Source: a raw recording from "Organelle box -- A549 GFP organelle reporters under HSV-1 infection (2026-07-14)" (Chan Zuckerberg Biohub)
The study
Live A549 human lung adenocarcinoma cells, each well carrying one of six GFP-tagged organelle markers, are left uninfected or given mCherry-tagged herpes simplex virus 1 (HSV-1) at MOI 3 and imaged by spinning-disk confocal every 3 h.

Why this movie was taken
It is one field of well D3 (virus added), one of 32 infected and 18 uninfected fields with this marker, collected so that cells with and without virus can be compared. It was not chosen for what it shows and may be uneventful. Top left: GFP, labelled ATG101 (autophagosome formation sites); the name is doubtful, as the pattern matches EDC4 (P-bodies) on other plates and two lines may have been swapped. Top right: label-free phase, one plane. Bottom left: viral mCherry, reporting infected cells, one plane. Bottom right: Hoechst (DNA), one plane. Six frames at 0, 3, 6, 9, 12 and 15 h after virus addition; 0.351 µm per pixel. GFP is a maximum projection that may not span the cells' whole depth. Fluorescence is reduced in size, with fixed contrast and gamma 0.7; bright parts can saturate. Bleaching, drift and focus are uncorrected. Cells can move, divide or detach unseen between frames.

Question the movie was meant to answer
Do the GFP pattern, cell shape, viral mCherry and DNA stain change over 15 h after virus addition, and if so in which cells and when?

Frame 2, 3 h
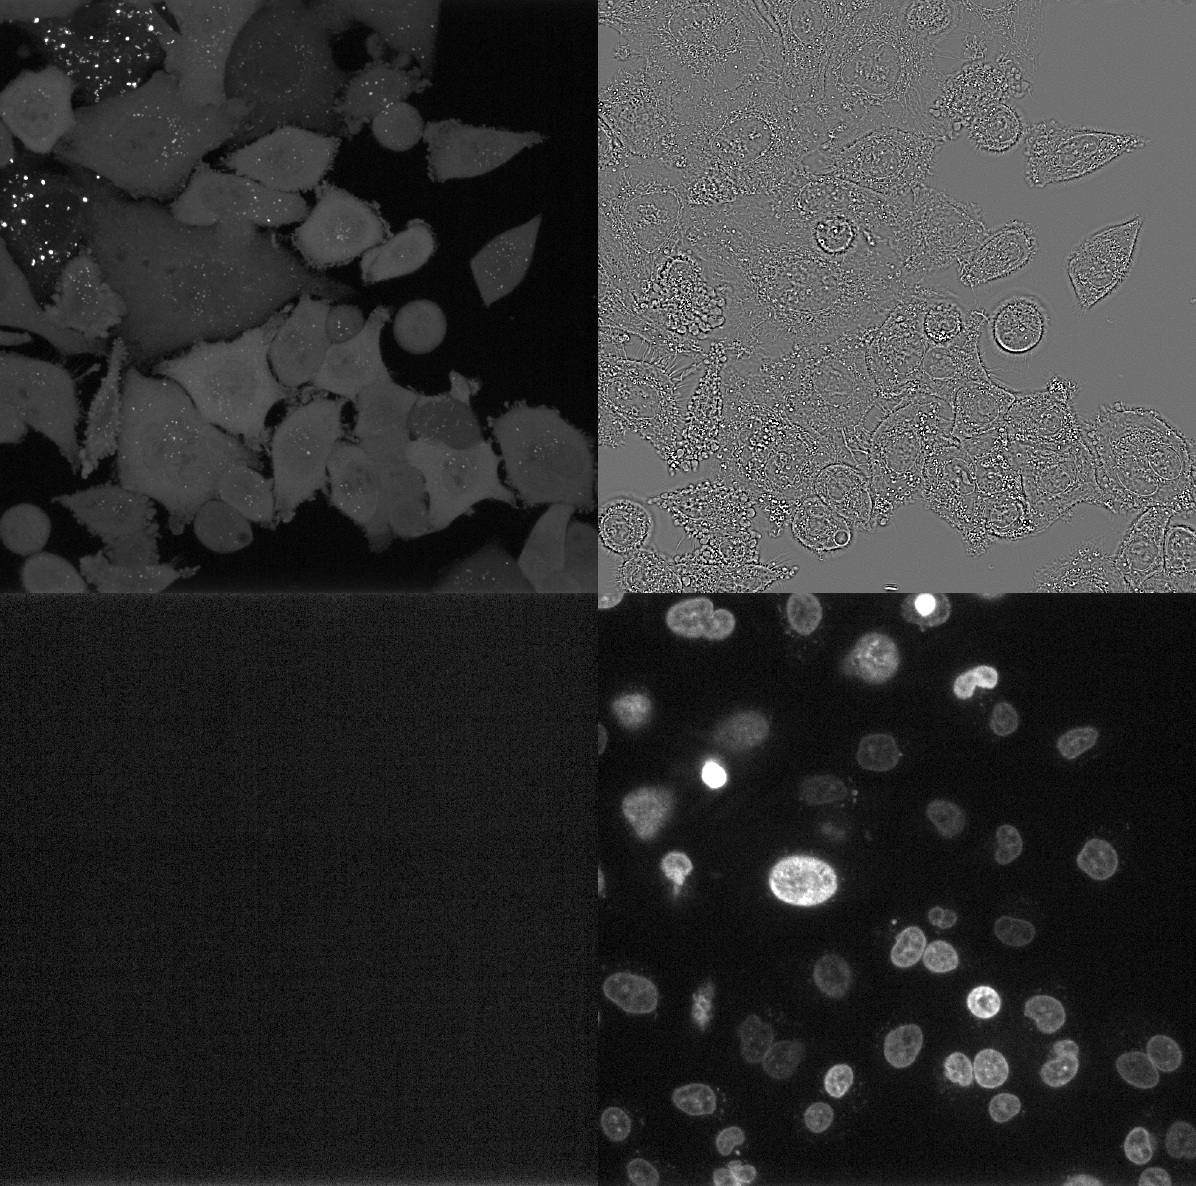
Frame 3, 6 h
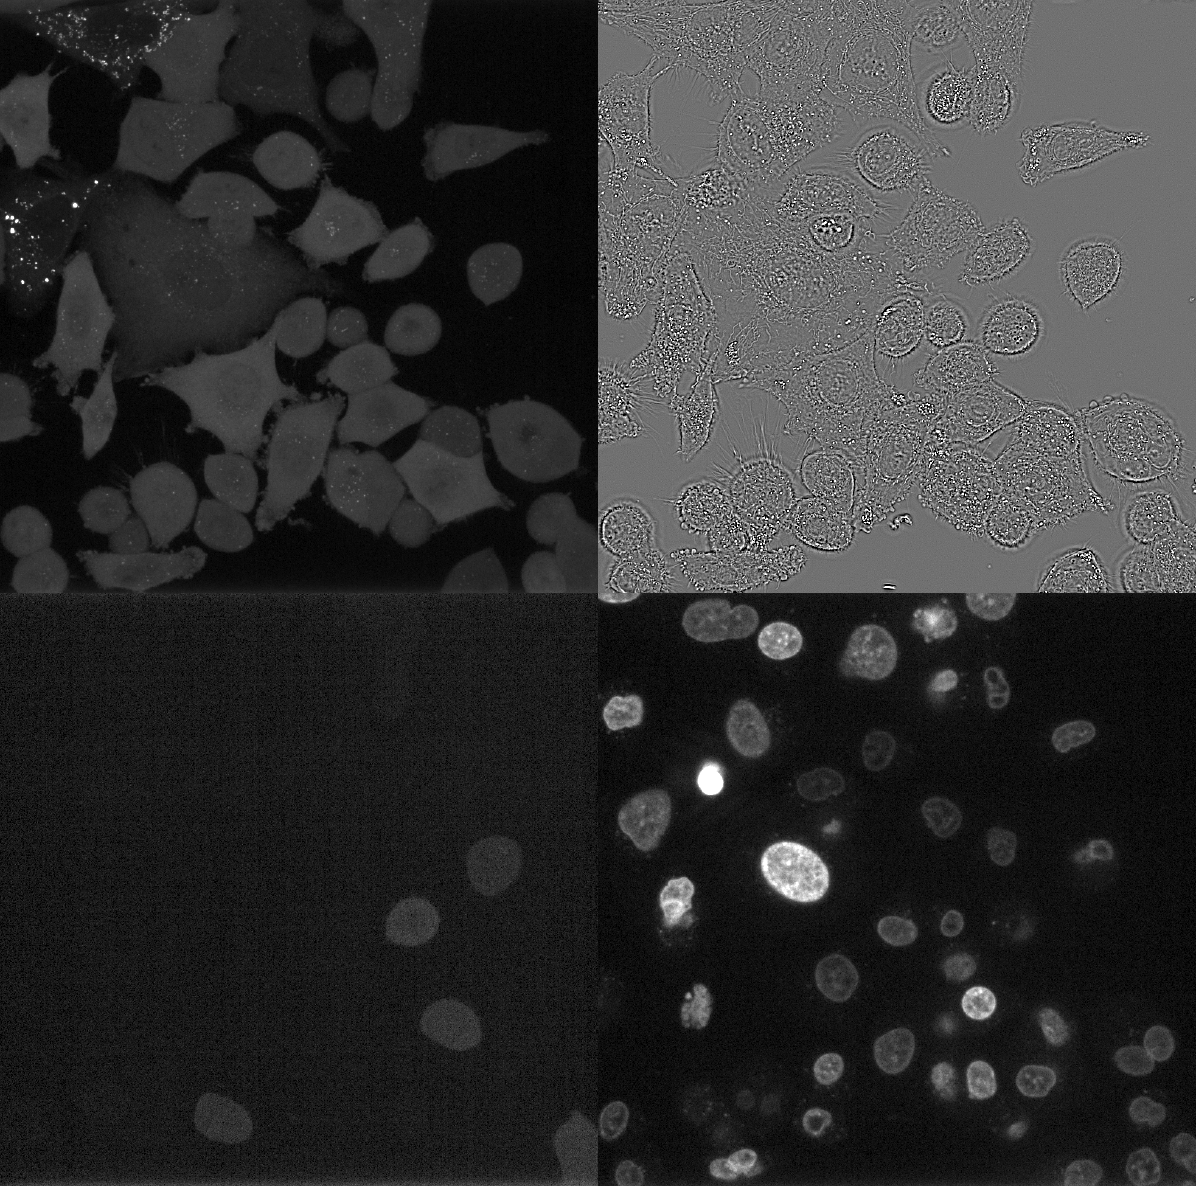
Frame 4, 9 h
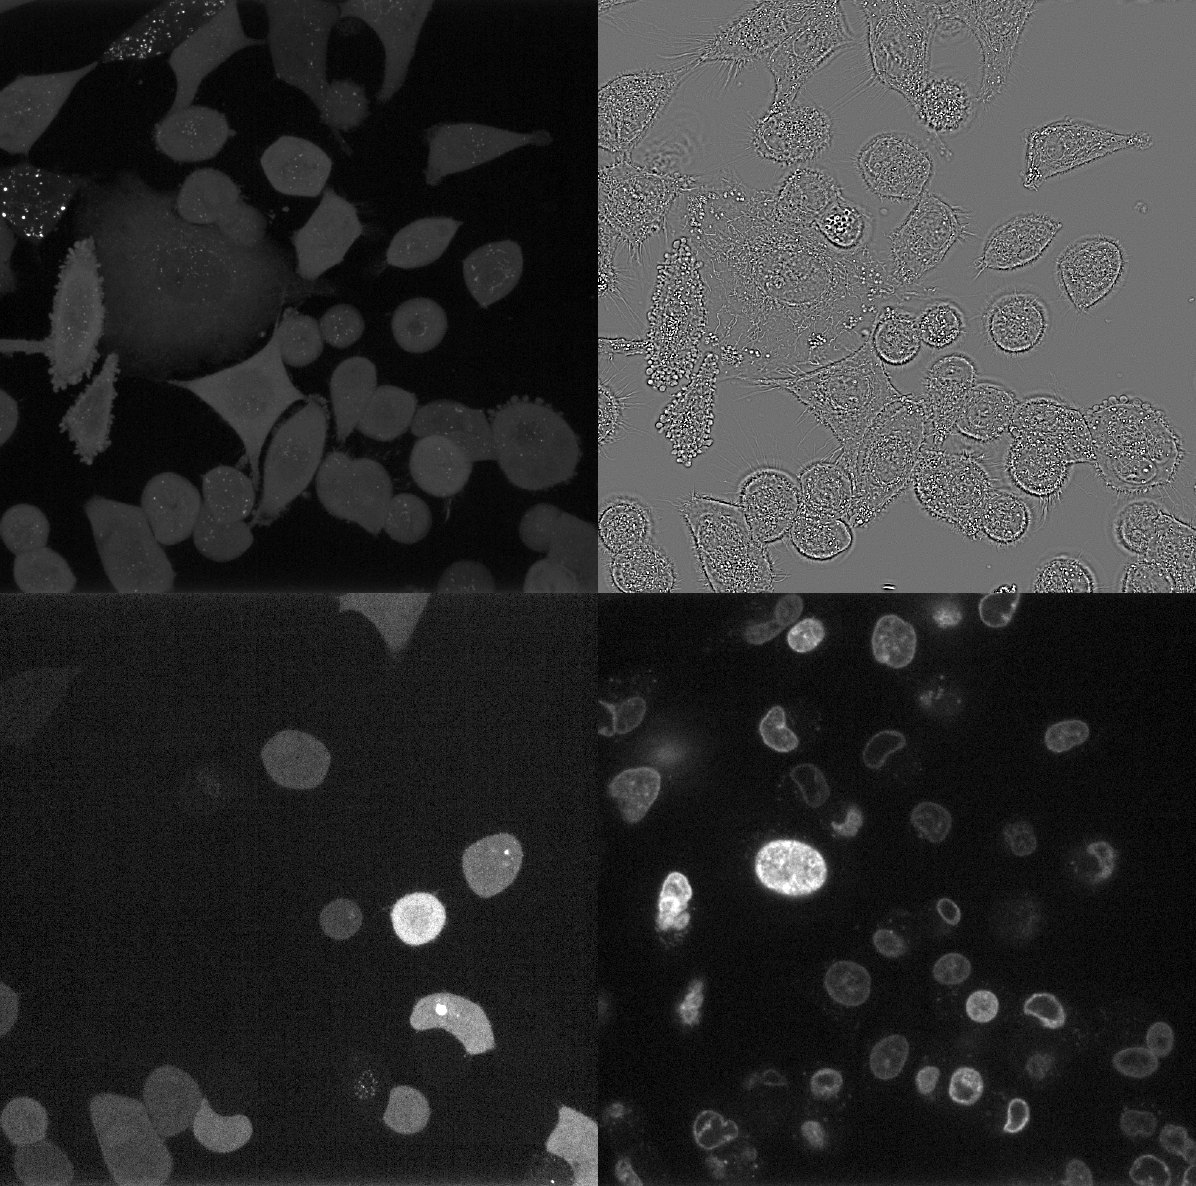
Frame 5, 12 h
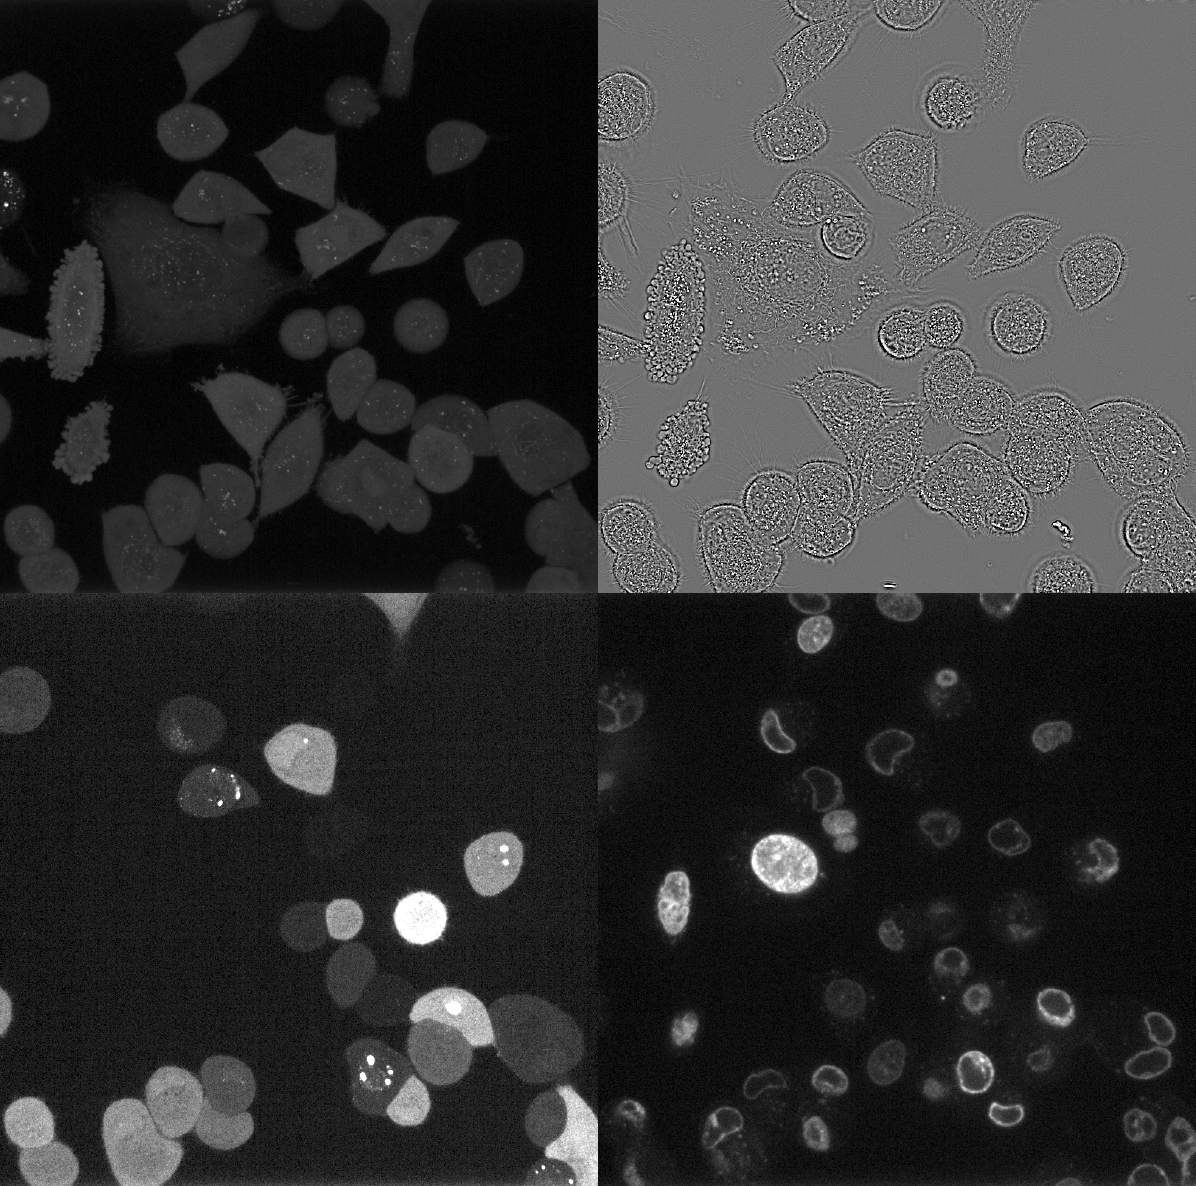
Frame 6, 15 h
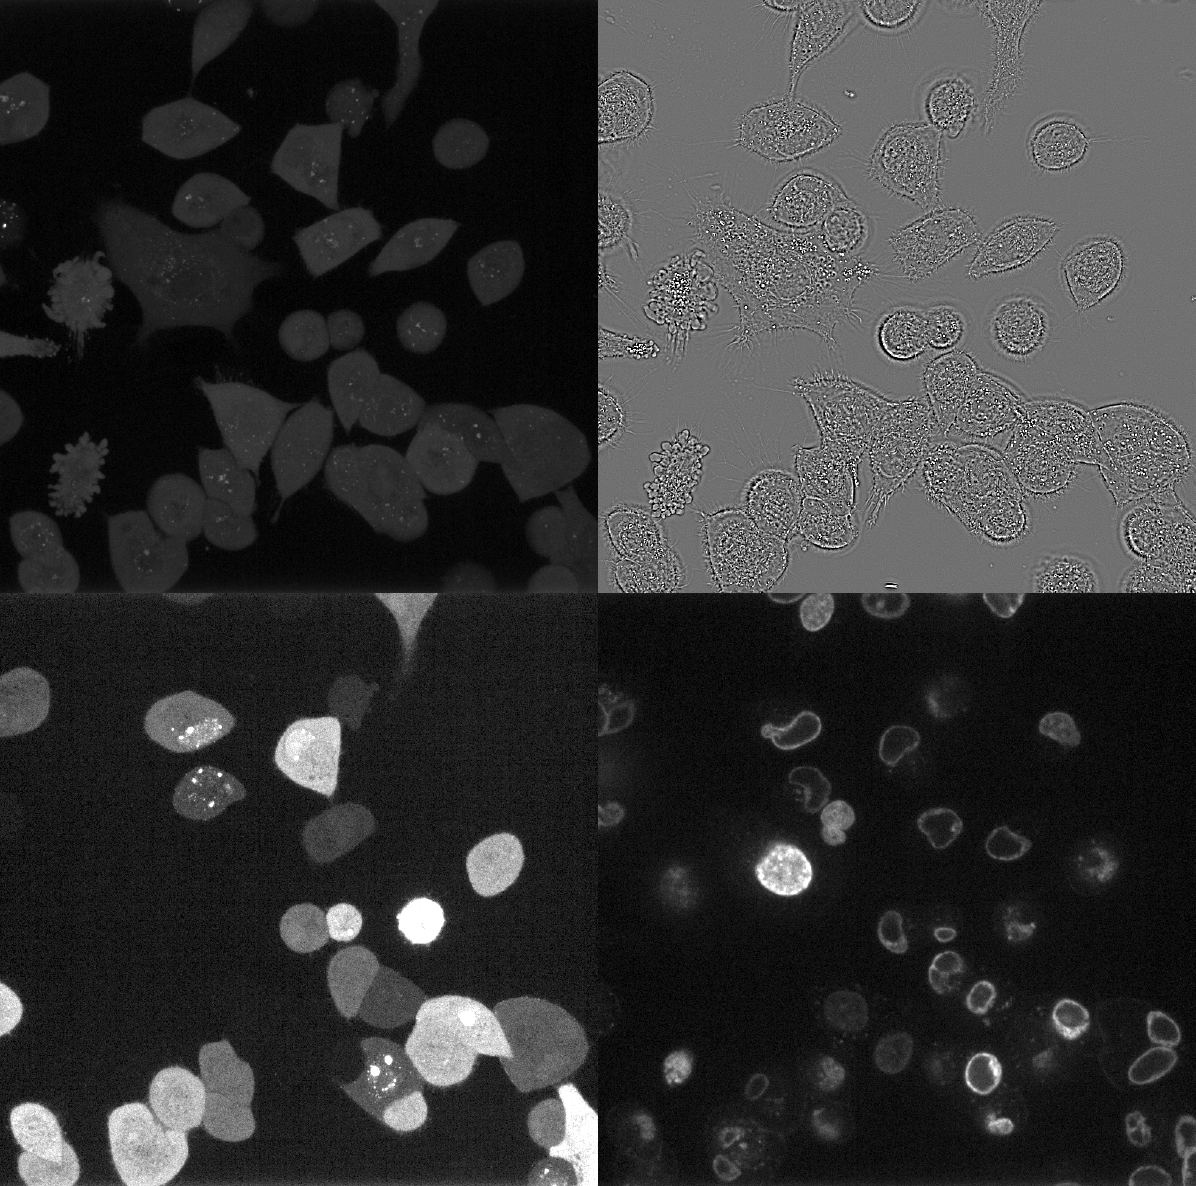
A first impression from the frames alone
Viral mCherry foci do not scale with whole-cell mCherry: dim cells carry the strongest foci, while the brightest sphere shows none. Frames: two cells go from fine nuclear-region dots at 9 h to a few large foci at 12 h, yet at 15 h their diffuse mCherry is still weak. The open-edge sphere fills evenly and saturates with no visible focus at 6 or 9 h, before saturation could hide one. A third dotted cell is bright in both pools by 15 h. Known: HSV-1 replication compartments start small, then grow and merge. Inference: foci and diffuse signal may be successive stages sampled too coarsely, or two courses, such as early nuclear assembly with delayed late expression. An unspecified tag and a single plane limit this.

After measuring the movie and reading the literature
Viral red dots do not track overall brightness
In cells infected with a red-tagged herpes virus, some cells first show the red signal as fine dots inside the nucleus that become a few larger blobs, while others at similar low brightness fill evenly with no bright dots, so the dots do not simply follow how much red signal a cell has.

The red viral signal takes two forms, an even fill of the cell and bright dots in the nucleus, and the two do not rise together. The tag is unnamed, and neither mechanism nor virus purity could be tested.

The named cells are as described. The lower dotted cell goes from eleven fine dots in a nearly dark cell at 9 h to large blobs at 12 and 15 h, with modest diffuse signal; the dots lie inside the rim of displaced host chromatin. The upper cell behaves alike, and the third becomes bright in both pools. The sphere fills evenly, but its lack of foci is a measured negative only at 6 h. Across cells, foci and diffuse level are mostly unrelated, so 'dim cells carry the strongest foci' is too strong.

Both patterns recur in three other infected fields from two wells, and two uninfected fields have no nuclear focus in 14 frames.

The stronger test follows 63 nuclei from darkness into signal. Thirteen began with several foci, 15 with one or two, 35 with none. Three hours later, 11/13 against 8/35 had foci; at matched brightness, 7/9 against 6/23. A texture score agrees, 7/10 against 4/37. By eye, nine of the thirteen are clear, and all nine keep their foci. Several things weaken this. Four of the thirteen are doubtful; the split is significant in one field taken alone; 11 of 35 smooth cells have foci called at some later frame; and two intermediate cells went from almost dark to many foci. Copied foci were recovered in 32/34 smooth cells at full strength, 22/34 at half and 1/34 at quarter strength. So smooth cells lack bright foci, but faint ones may be missed.

Display gamma, noise and saturation cannot make the clear dots, which are unsaturated and absent from uninfected wells. They can hide foci in bright cells, and one plane every 3 h can miss others. Thus a single stage of bright foci at a fixed diffuse level does not fit the imaged plane, but a short or faint stage remains open.

The likeliest reading is a late capsid-type fusion that assembles to different extents in different cells. Tagged VP26 is known to give nuclear grain and aggregates in only part of the cells (PMC3432071), so the dots and their growth are ordinary. Left as new is only the comparison of live cells from onset at matched brightness. A stock with both free mCherry and a fusion would look similar. Naming the tagged protein, then taking stacks every 15-30 min of a plaque-purified stock, would decide.

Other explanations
1. One sequence sampled too coarsely, or dim early foci missed (about 25%). For: 3 h gaps, quarter-strength foci are missed, a third of smooth cells have foci at a later frame, and foci can fade into bright fill. Against: smooth and clearly dotted cells coexist at the same low brightness, and 27/35 smooth cells lack 2 foci at the next frame. A single stage of bright foci at one fixed diffuse level is not compatible with the imaged plane.
2. Mixed virus stock, such as a capsid fusion plus a free-mCherry form (about 20%). For: uniform filling is what free mCherry gives and the record says mCherry 'fills infected cells'. Against, weakly: dotted cells also have diffuse signal and some cells switch, which co-infection at MOI 3 could also give. Not testable without the genotype.
3. Single-plane imaging missing foci as the main cause (about 5%). GFP but not mCherry has depth, so this cannot be tested; dotted nuclei show many dots in one plane over several frames.
4. Saturation, gamma, noise or segmentation alone: rejected for the clear dotted cells, which are unsaturated and absent in 14 uninfected frames; but these do cause 4 of 13 doubtful foci calls and blind the late bright cells.

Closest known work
Nearest: PMC3432071 (opened), Nagel et al. 2012, HSV-1 with tagged VP26. Same: nuclei classed none/single/grainy/aggregate; aggregates in only part of the cells (25% of nuclei at 6 h, 70% by 10 h with GFP-VP26), depending on tag, cell type and time. Differs: fixed cells for the time course; no following of single live cells and no comparison of foci with diffuse level in the passages read. What is left as new: the comparison of dotted and smooth live cells from onset at matched brightness.
PMC7948757 (opened): stages of HSV-1 in single cells with ICP0/gC and VP26/gM reporters. Same: large spread in stage. Differs: one ordered sequence; no foci/diffuse split in the passages read.
PMC11915863 (opened): HSV-1 strains with free mCherry and with mCherry-VP26; either kind could be the virus here.
PMC3116869 (opened): pseudorabies VP26-mRFP in nuclei beside a cell-filling soluble reporter; model for the mixed-stock rival.
PMC12716837 (opened): eYFP-VP26 nuclear puncta; cells progress at different rates.
PMC12153267 (abstract only): late-protein expression differs widely between cells.

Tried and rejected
A difference-of-Gaussians spot count called cell edges foci. A stricter ring rule missed large foci close together. The final rule uses the 75th percentile of a 7-pixel ring and still errs in noise: 4 of 13 foci onsets doubtful by eye. My first spike-in (34/34) used only bright foci and overstated sensitivity; the graded one replaces it. The sphere spike-in failed at 9 h, so absence there is by eye only. Hoechst at foci is only weakly below the nuclear median (median percentile 0.41, n=489), and in most movie-frames a substantial share, often about half, of all detected spots fell outside segmented nuclei; the nuclear location of the named cells rests on overlays. Next-frame diffuse level did not differ between the 13 and the 35 (medians 118 and 170, p=0.37), so there is no evidence that dotted cells express less. One script failed on a data type and was rerun.

